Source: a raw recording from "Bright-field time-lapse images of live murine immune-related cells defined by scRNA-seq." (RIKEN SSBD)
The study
The depositors filmed single live mouse cells in bright field, then isolated each with an automated cell picker and used single-cell RNA sequencing to give its type. One set covers three cell lines (T cell, leukemia, hematopoietic progenitor); another covers primary blood CD4+ T, CD8+ T and B cells.

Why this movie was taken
It is one of many recordings pairing a cell's appearance over time with its sequenced type. This cell was assigned to the hematopoietic progenitor line; the three lines were apparently imaged as a mixture (inferred from the file name). No treatment, stimulus or control is recorded; medium, temperature and substrate are unknown. Greyscale transmitted light, Nikon Ti2-E, 20x objective, one focal plane, no fluorescent marker: brightness is optical contrast and depends on focus. 30 frames, 1 min apart, 0 to 29 min, none dropped or averaged. The field is a 32 x 32 µm crop, enlarged 4x from 100 x 100 pixels (0.08 µm per pixel as shown), so fine detail is limited. The crop appears re-centred on the cell in each frame, so travel across the dish cannot be read.

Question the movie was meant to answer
What do the outline, size, internal texture and optical contrast of one live cell of this type look like over half an hour, and do they change?

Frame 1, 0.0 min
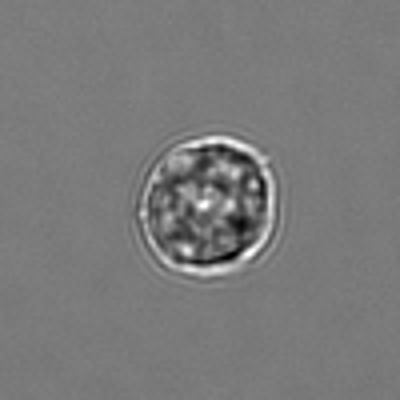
A single blood progenitor cell, assigned by sequencing to a mouse hematopoietic progenitor line, sits alone and nearly round, about 10 to 11 µm across. Cells of this kind typically grow in suspension: a contractile actin cortex under the plasma membrane, working against internal pressure, keeps them round unless adhesion or polarised actin growth breaks the symmetry. Progenitors generally have a large nucleus in a thin layer of cytoplasm carrying mitochondria, vesicles and ribosomes, and motors and thermal motion keep these organelles shifting.

The plasma membrane looks intact now, because the cell keeps a sharp, continuous edge and strong optical contrast against the medium, with no large blebs or fragments. The outline is slightly flattened in places, and two tiny projections, one on each flank, could be short microvilli or small ruffles, or attached particles. No leading edge or trailing uropod is visible, so the cell is not polarised for crawling at this moment. The coarse mottling inside probably combines chromatin, organelles and granules above and below the focal plane; no nuclear boundary can be traced.

Without a stimulus, the recording tests how much this shape and internal texture vary over half an hour, and whether the cell stays round, ruffles, polarises, divides or deteriorates.

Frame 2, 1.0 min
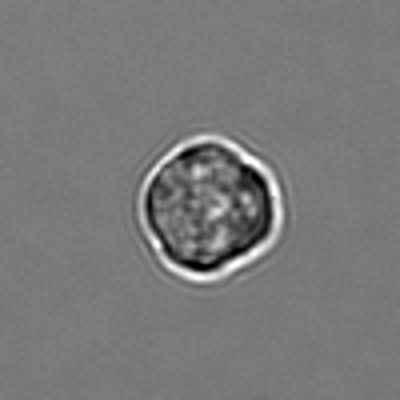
The progenitor's cortex is changing the cell's shape within a minute: the near-round outline now has broad, shallow bulges separated by slight dents, the clearest two bordering a bulge on one flank. Probably actomyosin tension has become uneven around the cortex, so pressurised cytoplasm pushes out where it is weaker, or local actin assembly is lifting broad ruffles. The edge remains continuous and no bulge dominates, so this looks like mild, unpolarised remodelling rather than crawling or the blebbing of a dying cell. A loosely held cell could also have rolled and shown a different profile.

The two small projections are no longer distinct, so they were either short-lived or have moved out of view. The internal mottling has been rearranged too, consistent with organelle movement or rotation. However, the thicker bright rim and softer interior suggest a focus shift, so neither the slightly larger apparent width nor the lower internal contrast shows swelling or a change in content.

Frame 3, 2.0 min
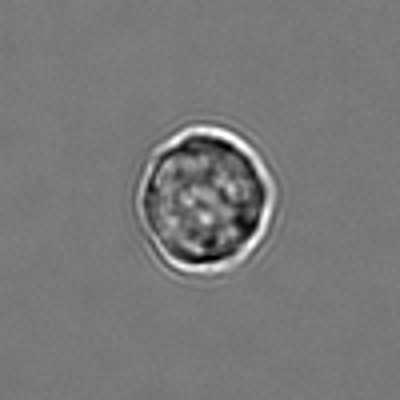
The progenitor's surface deformations are turning over within about a minute. The two dents that bordered the flank bulge have smoothed out, leaving a blunt corner, while a new shallow dent has formed on the opposite upper shoulder, beside a broad bulge. This fits a cortex in which actomyosin tension and actin assembly rise and fall locally: a weaker patch yields to internal pressure, then is reinforced and pulled back as another gives way. Rolling could also bring a different profile into view. Simple in-plane rotation explains it poorly, because no matching pair of dents reappears, but tilting out of the plane remains possible.

The cell stays about 11 µm across with an unbroken edge, so the remodelling shows no clear net swelling or shrinkage. With no bulge retained as a front, it still has no crawling polarity. The mottling has rearranged throughout, and no granule can be followed confidently, so organelle transport cannot be separated from rolling or a focus change.

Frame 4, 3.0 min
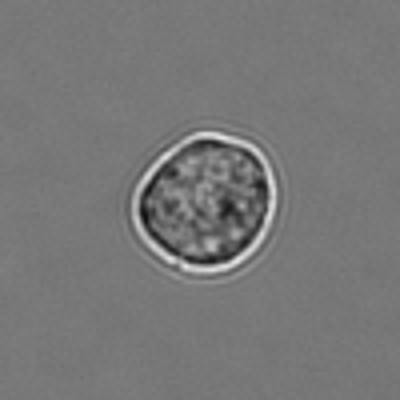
The progenitor's cortex is still being remodelled from minute to minute. The dent on the upper shoulder has opened into a long, nearly straight side, the blunt corner on the opposite flank has rounded off, and a shallow dip now lies between the top and that flank. Probably actomyosin tension has redistributed again, flattening one stretch of cortex while pressure rounds out its neighbours, although rolling could present a similar new profile. The cell remains about 11 µm across, and its blunt, rounded-triangular shape has no clear front or uropod.

A narrow break has appeared in the bright rim on the lower side. It could be a small membrane fold or cleft, or a tiny projection or particle disturbing the edge optically. Rupture is unlikely, because the cell keeps its size and contrast and no material is seen escaping.

The mottling has rearranged and looks finer and softer, but a focus change may contribute, so it does not establish faster organelle transport.

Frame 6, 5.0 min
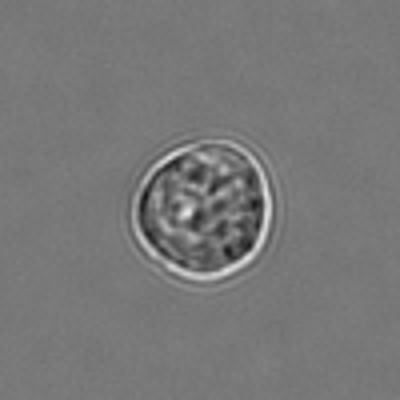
The progenitor's cortex keeps relaxing one deformation and making another. By 4 min the cell had lost the angular profile and the dip near its top, while a flatter stretch formed low on the opposite flank. By 5 min that stretch had partly rounded out again. Uneven actomyosin tension probably shifts around the cortex without settling into a polarity axis, though rolling could contribute. The cell is still about 11 µm across, with no sustained protrusion or blebbing.

The narrow rim break was absent at 4 min, but a faint step is back near the same place at 5 min. A small fold or attached particle moving in and out of focus would explain this; the cell's preserved size and contrast further weaken rupture.

Organelles and other internal material now show as sharper strands and spots, with a curved band parallel to the lower edge. That band could be part of the nuclear boundary or organelles packed around it, but the thinner rim points to a focus shift, so the sharper texture need not mean new contents.

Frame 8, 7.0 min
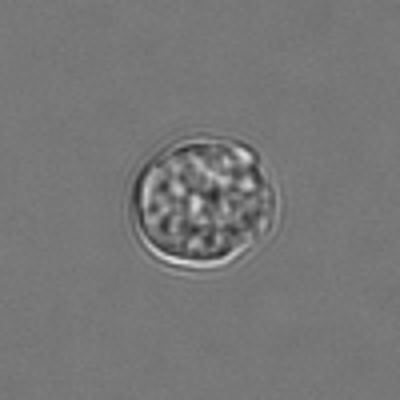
The progenitor is now pushing out its surface more strongly than before, on one flank and then on the opposite one. At 6 min the thick, smooth rim along one upper flank gave way to a thin, beaded edge. By 7 min that flank was smooth again, while the other side carried a broad, shallow lobe with a faint edge, set off by a notch at the upper shoulder.

The lobe's weak contrast suggests that it is thinner than the cell body, so local actin assembly is probably raising a ruffle or thin sheet. A shallow bleb, where membrane bulges over a weakened cortex, is also possible. Either the activity switched sides within a minute, as in an unpolarised cell, or the cell rolled and carried one active patch around. Part of the rim's fading could come from tilt or focus.

The cell is slightly wider across the lobe and shorter at right angles to it, which fits a change of shape rather than swelling. One frame cannot show whether the lobe will become a stable front.

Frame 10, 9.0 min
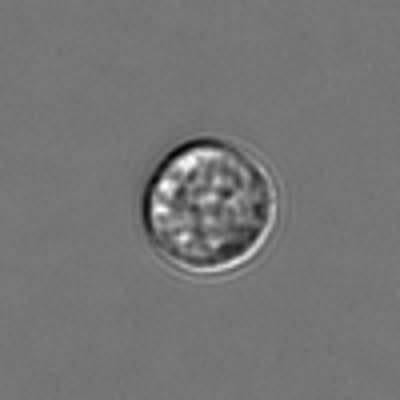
The progenitor has pulled back its thin lobe and rounded up, so the lobe was a transient protrusion rather than the start of a crawling front. By 8 min the lobe and its shoulder notch were gone, leaving a blunt corner on that flank, while a faint, beaded edge had appeared along the neighbouring lower side. By 9 min that side had a smooth, continuous rim again, and the cell was nearly circular at about 10.5 to 11 µm, with only a slight flattening on one upper flank.

Probably local actin assembly stopped and cortical tension drew the membrane back in. The weak-edged region's shift to an adjacent side before it vanished could reflect a patch of actin activity travelling around the cortex, or a rolling cell carrying one patch out of view. Retraction within a minute or two fits either a ruffle or a bleb.

The stronger one-sided shading and bright spots beneath the edge probably come from tilt or focus, so they do not establish organelle clustering.

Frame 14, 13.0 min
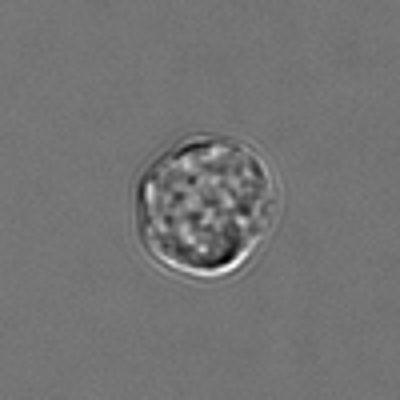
The progenitor's surface keeps remodelling, and the cell may also be turning. At 10 min it carries a tiny bead on one flank. A similar feature sits on the lower flank at 11 min and on the lower edge at 12 min, always progressing the same way around the rim, by very roughly 30 to 60 degrees per minute. If it is one particle or small membrane projection, either the whole cell is rotating or cortical flow is carrying it. Frames a minute apart cannot prove its identity. The interior does not settle it either: its mottling keeps no recognisable pattern from one minute to the next at any angle, as expected if organelles reshuffle, the cell tumbles out of plane or focus changes, but not if a rigid cell simply spins in plane at constant focus.

The outline also turns angular, with a long flattened side at 12 min, so shape changes accompany any turning. By 13 min a shallow, faint-edged lobe bulges from one flank, resembling the one at 7 min, and the opposite shoulder is dented. This fits another transient ruffle or bleb, or the earlier active patch rolling back into view. The cell's size shows no clear net change.

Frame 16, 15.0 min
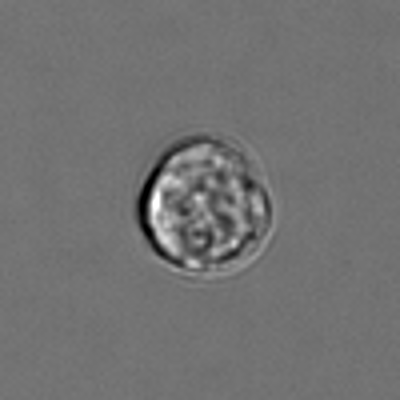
The progenitor has withdrawn one lobe and raised another bulge on the same flank, again without settling on a front. By 14 min the faint-edged lobe was gone and a smooth rim had returned there, while a pale fold lay at the neighbouring shoulder. By 15 min a rounded cap, roughly 4 to 5 µm across its base and 1 to 2 µm high, protrudes from the granular body on that flank between two notches. A narrow, pale margin bridges the notches and continues along the lower flank, so the notches may be dents in the organelle-rich cytoplasm rather than in the plasma membrane.

A bleb would explain the domed shape: cortex locally weakens or detaches, and pressure pushes the membrane out. In other cells blebs expand for about 10 to 30 s and retract over 1 to 2 min (PMC4632591), so this one could have formed between frames. The pale margin fits a thin sheet or ruffle at least as well, with thicker cytoplasm pushing partway into it; the shoulder fold rolled into profile remains possible.

A ring about 2 µm wide near the lower edge could be a vesicle or vacuole, or a defocused granule. Overall size is steady at about 11 µm, and one bulge does not indicate death.

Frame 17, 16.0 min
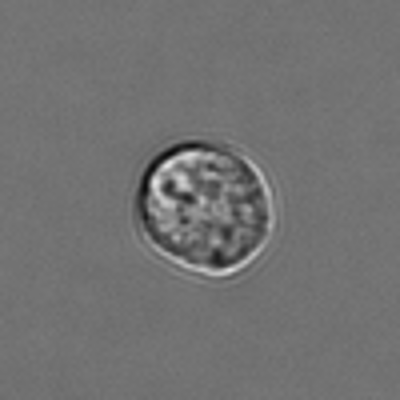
The progenitor has lost its domed bulge within a minute and smoothed out that flank, with neither of the bounding notches left. This timing fits bleb retraction, in which actin and myosin reassemble under the detached membrane and pull it back, although a ruffle could also collapse this fast. In-plane rotation alone cannot explain the loss, because no matching cap appears elsewhere around the edge; rolling could still have hidden it above or below the cell.

The cortex has not become uniform: the lower side is now flattened and meets the opposite flank at a blunt corner, probably another local tension difference. The cell remains about 10.5 to 11 µm across with an unbroken edge, which argues against progressive blebbing or deterioration so far.

The ring-like structure is no longer recognisable, and a curved dark body about 2.5 to 3 µm long lies near the upper flank. It could be clustered organelles or a nuclear fold, but the changed rim suggests a focus or tilt shift, so it need not be new.

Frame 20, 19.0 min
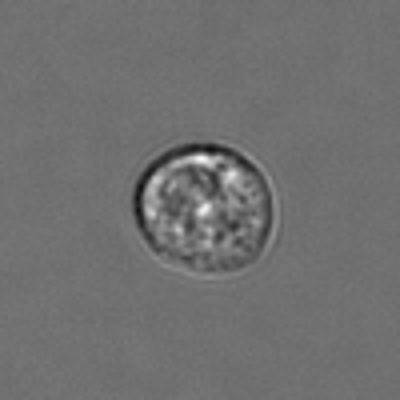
The progenitor has gone through another cycle of bulging and recovery, this time mainly across its lower side. By 17 min the flattened side had filled out into a shallow, faint-edged lobe, set off by a step at one end, and a clear margin just under 1 µm wide bordered the adjoining flank. By 18 min the lobe was a broad cap, roughly 7 to 8 µm across its base, with a notch farther up the flank, while the opposite upper flank had flattened. By 19 min the cap, notch and margin were gone and the outline was smooth again.

The cap's wide base and mottled contents suggest that pressure pushed cytoplasm out beneath a slackened stretch of cortex, which then regained tension; a broad ruffle or rolling could also contribute. The margin beside it holds no visible granules, so organelle-poor cytoplasm, in a shallow bleb or a thin actin sheet, was probably advancing at the same time. The cell remains about 11 µm across, so repeated bulging has brought neither clear net swelling nor a lasting front.

A rounded region 4 to 5 µm wide now stands out beneath the upper flank. It could be part of the nucleus or clustered organelles, newly revealed by rolling or a focus shift. The curved dark body from 16 min cannot be followed reliably.

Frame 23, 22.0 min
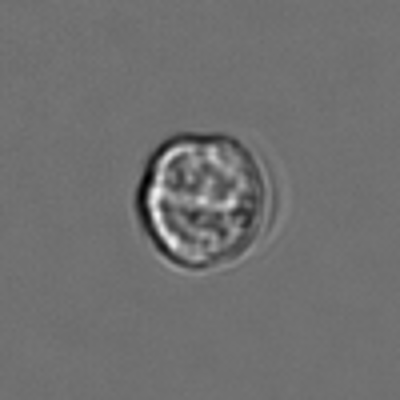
The progenitor is now pushing out large, clear protrusions at changing positions around it. At 20 min a very faint, rounded outline extends 4 to 5 µm beyond the lower flank. At 21 min a similar one arches 2 to 3 µm over the top and adjoining shoulder, and at 22 min a shallower crescent reaches about 2 µm beyond one flank. Their smooth arcs and lack of visible granules fit thin actin sheets spreading from the body, or blebs filled with organelle-poor cytoplasm. Their edges are many times weaker than the body's rim, which suggests that they are thin or lie out of focus. A protrusion travelling around the cortex is possible, but these positions give no consistent direction, so separate protrusions or rolling are equally possible. Because the outlines are so faint, an optical or image-processing ghost cannot be excluded.

The main body remains about 11 µm across with strong contrast, so lysis is not evident, although stress blebbing is possible. At 22 min a band separates two darker internal regions, perhaps a nuclear fold or organelles between lobes. The shallow dent at the top does not line up with it, so this is not evidence of division.

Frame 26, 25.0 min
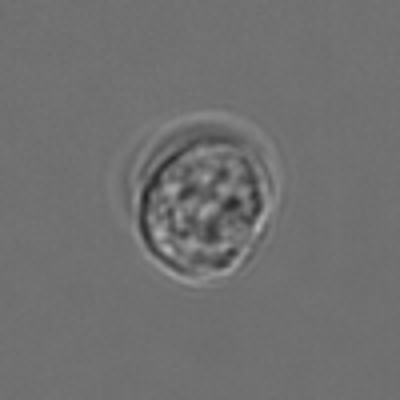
The progenitor extends a large, clear protrusion and within a minute no longer shows it there; a thin sheet or a flattened bleb are the likeliest readings. The 22 min crescent is gone at 23 min, leaving a blunt corner on that flank. By 24 min a smooth dome, about 10 µm across its base and 5 to 6 µm high, extends from the lower flank, the same side as the faint outline at 20 min. By 25 min it is gone, and a broad arch reaches about 2 µm beyond the top and upper flank.

The continuous boundary and almost granule-free interior would fit membrane detaching from the cortex and filling with fluid cytoplasm while organelles stay behind, or a sheet filled with actin that excludes them. Its depth is the clue: a dome as deep as it is wide would hold roughly 40% of the body's volume, yet the body does not visibly shrink as it appears, and the dome's rim and interior are much fainter than the body's. It is therefore probably flat, unless water entered or the body changed height. Blebs in other cells take 1 to 2 min to retract (PMC4632591), so loss within a minute would be quick but possible; a protrusion travelling around the cell, or rolling, could also have moved it. The dome makes the ghost explanation of the earlier faint outlines less likely.

Stress or early injury is possible, but lysis is not evident. Another cell of this line in the same dataset carries a similar faint flap for about four minutes, then rounds up intact, so a clear protrusion need not mean damage.

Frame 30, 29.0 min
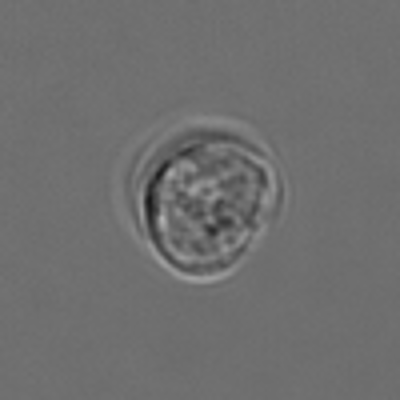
The progenitor now keeps a clear margin on one side throughout, and the margin's width fluctuates from minute to minute. At 26 min the arch has narrowed to about 1 µm and the granular body is nearly circular, about 10.7 µm across. It widens again to about 2 µm at 27 min, narrows at 28 min, when a clear cap also fills a dent in the granular body at the upper shoulder, and reaches about 2 µm beyond the top and both upper flanks at 29 min. It never disappears, so this is not a run of full retractions.

Probably one stretch of the cell edge holds an organelle-poor sheet of cytoplasm, supported by actin, whose edge ruffles or advances and retreats. A patch of weakly attached membrane that repeatedly partly fills and is pulled back would look similar. Four minutes on the same side is longer than any earlier protrusion lasted and could be early polarity, although travel cannot be read here. Defocus or tilt could exaggerate the faint outer lines.

Over the half hour, the cell's outline changes repeatedly, more strongly toward the end, while its main body stays about 10 to 11.5 µm across. It shows no division, lysis or clear crawling front; whether the late activity reflects stress or normal motility remains unresolved.

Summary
A blood progenitor's round shape generally reflects a contractile actomyosin cortex resisting internal pressure; where cortical tension falls, membrane detaches or actin assembles, the surface bulges until the cortex recovers. This movie shows the shape changes but not the molecules.

The cell began nearly round (0 min), then made and lost shallow dents and flattened sides within about a minute (1 to 5 min). Faint-edged lobes came and went at 7 and 13 min, a domed bulge at 15 min and a broad cap at 18 min, with a smooth outline restored by 19 min. Narrow clear margins showed briefly at 15 and 17 min. A bead moving around the rim from 10 to 12 min hints at rotation or cortical flow.

From 20 min the protrusions became larger and mostly clear: a very faint one reached 4 to 5 µm beyond the lower flank at 20 min, and a sharper dome 5 to 6 µm high stood on the same flank at 24 min. They are thin sheets or flattened blebs; the dome was probably flat, because the body did not shrink as it appeared. From 25 to 29 min a clear margin stayed over the top and upper flanks, its width varying between about 1 and 2 µm. No division, lysis or stable crawling front appeared.

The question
The movie answers this partly. The cell's outline clearly changes: it is nearly round at 0 min, a rounded triangle at 3 min, lobed at 13 min, smooth again at 19 min, and bordered by a clear margin at 29 min. The granular body stays about 10 to 11.5 µm across, with no clear net growth or shrinkage. Adding the margin makes the 29 min profile roughly 12 by 13 µm, but volume cannot be measured from one plane.

Internal texture stays mottled but keeps no recognisable pattern from minute to minute, so organelle movement, tumbling and focus cannot be separated. The strong, even rim of the first minutes becomes weaker and one-sided by about 9 min. The dark side mostly stays on the same side of the image, whatever shape the cell takes, and another progenitor's movie shows it on much the same side, so illumination and focus explain it better than a change in the cell. One cell cannot show what is typical of this line.

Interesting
1. The progenitor's protrusions enlarge and lose visible granules after 20 min. This could mean weakening membrane–cortex attachment, from stress or early injury, or thin actin sheets spreading in normal motility. I am fairly confident of the change, but not its cause. A second cell of this line carried a similar faint flap and then rounded up intact, which weakens injury as the default. Faster imaging with membrane and F-actin labels would separate blebs from actin sheets; a viability dye, less light and myosin inhibition would test the cause.

2. The clear margin stays over the same side from 25 to 29 min, wider at 25, 27 and 29 min and narrower at 26 and 28 min. This could be a ruffling actin sheet, a persistently weak cortical patch or early polarity. Confidence is moderate that it persists and low about its cause, because tilt could contribute. Three-dimensional imaging of F-actin, myosin and ezrin, with a fixed surface landmark, would test it.

3. A bead appears to travel around the rim from 10 to 12 min, at very roughly 30 to 60 degrees per minute. It could report whole-cell rotation or cortical flow, or be different particles; the interior texture gives no support for simple in-plane spinning. Confidence is low. Tracking surface beads together with a labelled nucleus every few seconds would separate these.

